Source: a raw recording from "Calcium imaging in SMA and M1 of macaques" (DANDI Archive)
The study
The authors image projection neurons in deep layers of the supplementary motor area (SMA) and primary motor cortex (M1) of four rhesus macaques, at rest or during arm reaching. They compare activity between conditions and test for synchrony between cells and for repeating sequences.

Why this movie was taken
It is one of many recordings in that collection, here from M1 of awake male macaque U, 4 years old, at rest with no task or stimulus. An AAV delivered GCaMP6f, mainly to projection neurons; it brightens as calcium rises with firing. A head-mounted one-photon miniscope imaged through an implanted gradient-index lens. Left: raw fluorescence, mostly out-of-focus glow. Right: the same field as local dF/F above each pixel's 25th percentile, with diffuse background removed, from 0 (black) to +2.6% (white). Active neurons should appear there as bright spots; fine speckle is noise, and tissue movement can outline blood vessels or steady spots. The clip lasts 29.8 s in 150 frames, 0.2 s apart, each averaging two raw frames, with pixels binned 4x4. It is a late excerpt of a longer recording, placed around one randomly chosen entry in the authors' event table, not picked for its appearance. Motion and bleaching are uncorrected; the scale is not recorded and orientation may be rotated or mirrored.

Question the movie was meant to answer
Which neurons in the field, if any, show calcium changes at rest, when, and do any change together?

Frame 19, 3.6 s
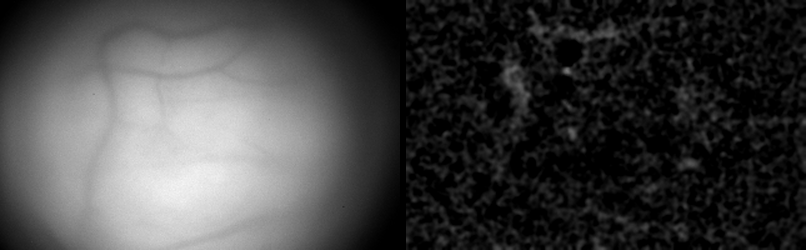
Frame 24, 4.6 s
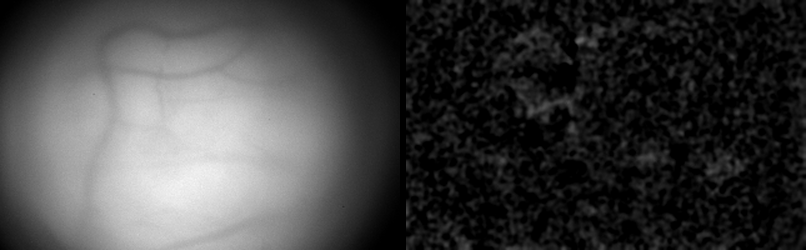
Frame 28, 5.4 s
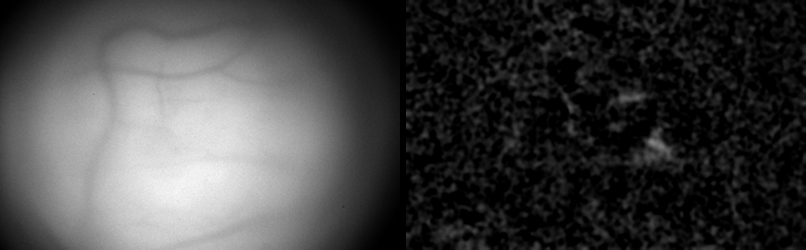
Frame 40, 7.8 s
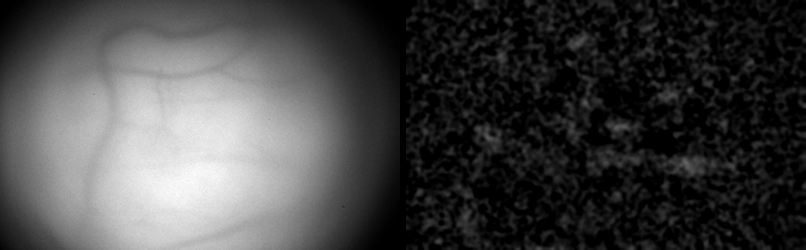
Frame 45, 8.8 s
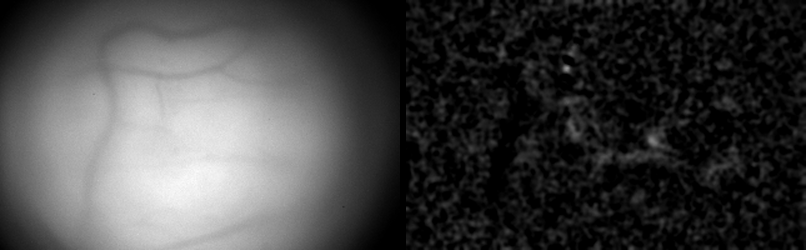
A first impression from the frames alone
One pale boundary seems traceable through a flow reversal and becomes the leading end of the long-lasting bright segment. Seen: a compact pale spot stands near the lower arc at 3.4 s, climbs toward the upper arc until about 5 s, stops, then comes back down. It passes about the same level by 9 to 10 s and appears continuous with the lower tip of the streak at 11.8 to 14.4 s and of the bright segment to the end. The notes treated these as separate episodes. By eye, the return looks fastest at about 6 to 10 s, drops to less than half that by about 18 to 22 s, and may speed up slightly after 24 s. Inference: the tip is a persistent interface (a plasma gap, or possibly a pale white cell) that reports the local pressure difference changing sign. A neuron would not follow this path. Flow reversal in capillary loops is known in other work. A continuous record of one reversing, almost stalling column in deep cortex of an awake macaque, made visible only by GCaMP backlight, seems unusual.

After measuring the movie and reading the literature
Blood in a monkey-brain vessel slows, then reverses
In one fine vessel of an awake monkey's motor cortex, a column that is most likely red blood cells slowed, stopped at about 5-6 s and then crept backwards to the end of the clip, leaving a pale stretch that looks like a bright object in a movie made to show active neurons.

Tests missing: no label for plasma or red cells, no vessel diameter, no footage beyond the clip, no pulse or movement record. Cell identity, pressure and cause are therefore untested. This is one event in one vessel.

What looks like a moving bright body is most likely blood leaving a fine vessel. In the raw panel a thin dark line joins the upper arc at 0.6-1.8 s. By 28-30 s its upper end has retreated below the lower arc. Where it has gone, brightness returns to about that of the neighbouring tissue (at most 1.6% above it), as expected if a shadow has been lost. A firing neuron should stand out more clearly.

Kymographs of both panels show bands rising from the start, stopping at 5-6 s and coming back. Steps on the vessel are strong (median R2 0.75) and weak on five parallel lines (0.05-0.12), although one of those lines was also loosely ordered. Against a shuffled null, upward motion before 4.4 s reaches p<0.05 in 3 of 7 windows, and downward motion at 6.4-13 s in 6 of 7. Frame shifts are at most half a pixel. The reversal is real.

Two details are corrected. The pale spot is a narrow gap between the main dark column and a small packet behind it; the long bright segment is the pale stretch behind that packet. The two boundaries blur at 14-17 s at the lower-arc crossing, so unbroken identity is likely, not proven. And the upward motion began before 3.4 s.

Another recording from the same monkey (183) contains what registration indicates is the same vessel, with bands moving up in 11 of 11 windows and no reversal. Speed there falls three- to fourfold along the vessel. In the main clip upper and lower parts also move at different speeds at the same moment. Part of the tip's slowdown is therefore probably place. But not all: normalised speeds in three stretches overlap (0.10, 0.09, 0.14), and the near-stall at 11-16.5 s is about 0.03. The tip is not a clean pressure gauge, and a real temporal slowing remains.

Projection, averaging and the display baseline could blur or brighten the bands but not make them turn, since the turn is in raw fluorescence. The excerpt hides the true duration.

The source paper treats vessels only as profiles to reject. Occasional reversal in mouse cortical capillaries is in print (PMC9191662), as are brief stalls (PMC12340613). What is left as new is one slow macaque example seen without dye. Its practical value is a warning that flow can mimic a long calcium event in one-photon data.

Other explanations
1. Active neuron or dendrite (<3%): against, the bright segment barely if at all exceeds flanking tissue, its edge travels along the vessel, and earlier bands turn with it. For: the ratio reaches 1.016 at s=65-70.
2. Separate events at fixed sites (about 7%): against, ordered passage and bands continuous by eye. For: the step time jumps from 10.0 s (s=56) to 17.0 s (s=60) exactly at the lower-arc crossing, where two boundaries blur.
3. Tissue motion or focus drift (<3%): frame shifts of at most 0.5 px against about 45 px of travel; off-vessel lines lack the step. Slow z drift is not excluded for the final brightness. Mean raw level fell from 167.9 to 161.8.
4. White cell as the pale spot or as a plug (10-15% for involvement): a compact pale spot would fit; not resolvable.
5. Pericyte constriction squeezing red cells out (about 10% as cause): would also leave a pale vessel; calibre not measurable. Against as sole cause, windows well below the tip drift the same way.
6. Tip as a reporter of falling pressure difference (about 35% for a real temporal slowdown): for, the near-stall at 11-16.5 s; against, same-time speeds differ along the vessel and the normalised stretches overlap.

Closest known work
Nearest: PMC9191662 (opened): two-photon at 1,000 frames/s in mouse cortex (awake, per its abstract); "In some capillaries, blood flow even occasionally reversed direction", with sign changes in kymograph slopes (Movies S4, S5). Same: spontaneous capillary reversal read from kymographs. Left as new: the species and area (macaque M1), label-free shadows on one-photon glow, and a slow reversal still running after about 24 s.
PMC12340613 (opened): stalls, mostly brief, in healthy awake mouse capillaries with local hypoxia. Same: transient loss of flow; differs: no reversal in the passages read.
PMC6750893 (opened; no match for reversal terms): red cells and velocity balance at capillary bifurcations; mechanism only.
PMC8382832 (opened): macaque V1 microendoscopic GCaMP; vessels only as landmarks in the passages found.
PMC13345946 (opened; no match for red cell or reversal terms): miniscope for neural activity and haemodynamics, from its abstract.

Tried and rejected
- Free edge tracking: slipped near the lower arc; replaced there by step fits and a zoomed kymograph.
- Sliding-window correlation velocity: mixed. The upper window gave -2.0 px/s at 22 s and the lower window up and down values at low correlation (0.23-0.39) before 8 s. Not relied on.
- Gradient speeds: low r in several windows (s=30 at 12-21 s gave -0.33, r=-0.08) and biased on fast flow.
- My earlier claim that the slowdown is mainly place and that the normalised speed rises: withdrawn after a check (overlapping intervals, near-stall).
- Bright segment as labelled cell: disfavoured by cross-profiles.
- Horizontal branch in the main clip: one-way streaks by eye; the short oblique segment not resolvable.
- Processing as cause. Projection: one plane, so a crossing vessel in depth can blur the boundaries at the lower arc but not move them. Averaging: 0.2 s frames could alias fast flow, as possibly in 183, but the slow bands here are followed frame to frame. Excerpting: hides what came before and after, so the duration is a minimum. The 25th-percentile baseline shapes which stretches look bright, but the motion is in the raw panel. Largest frame differences (frames 110, 111, 127) fall after the turn.

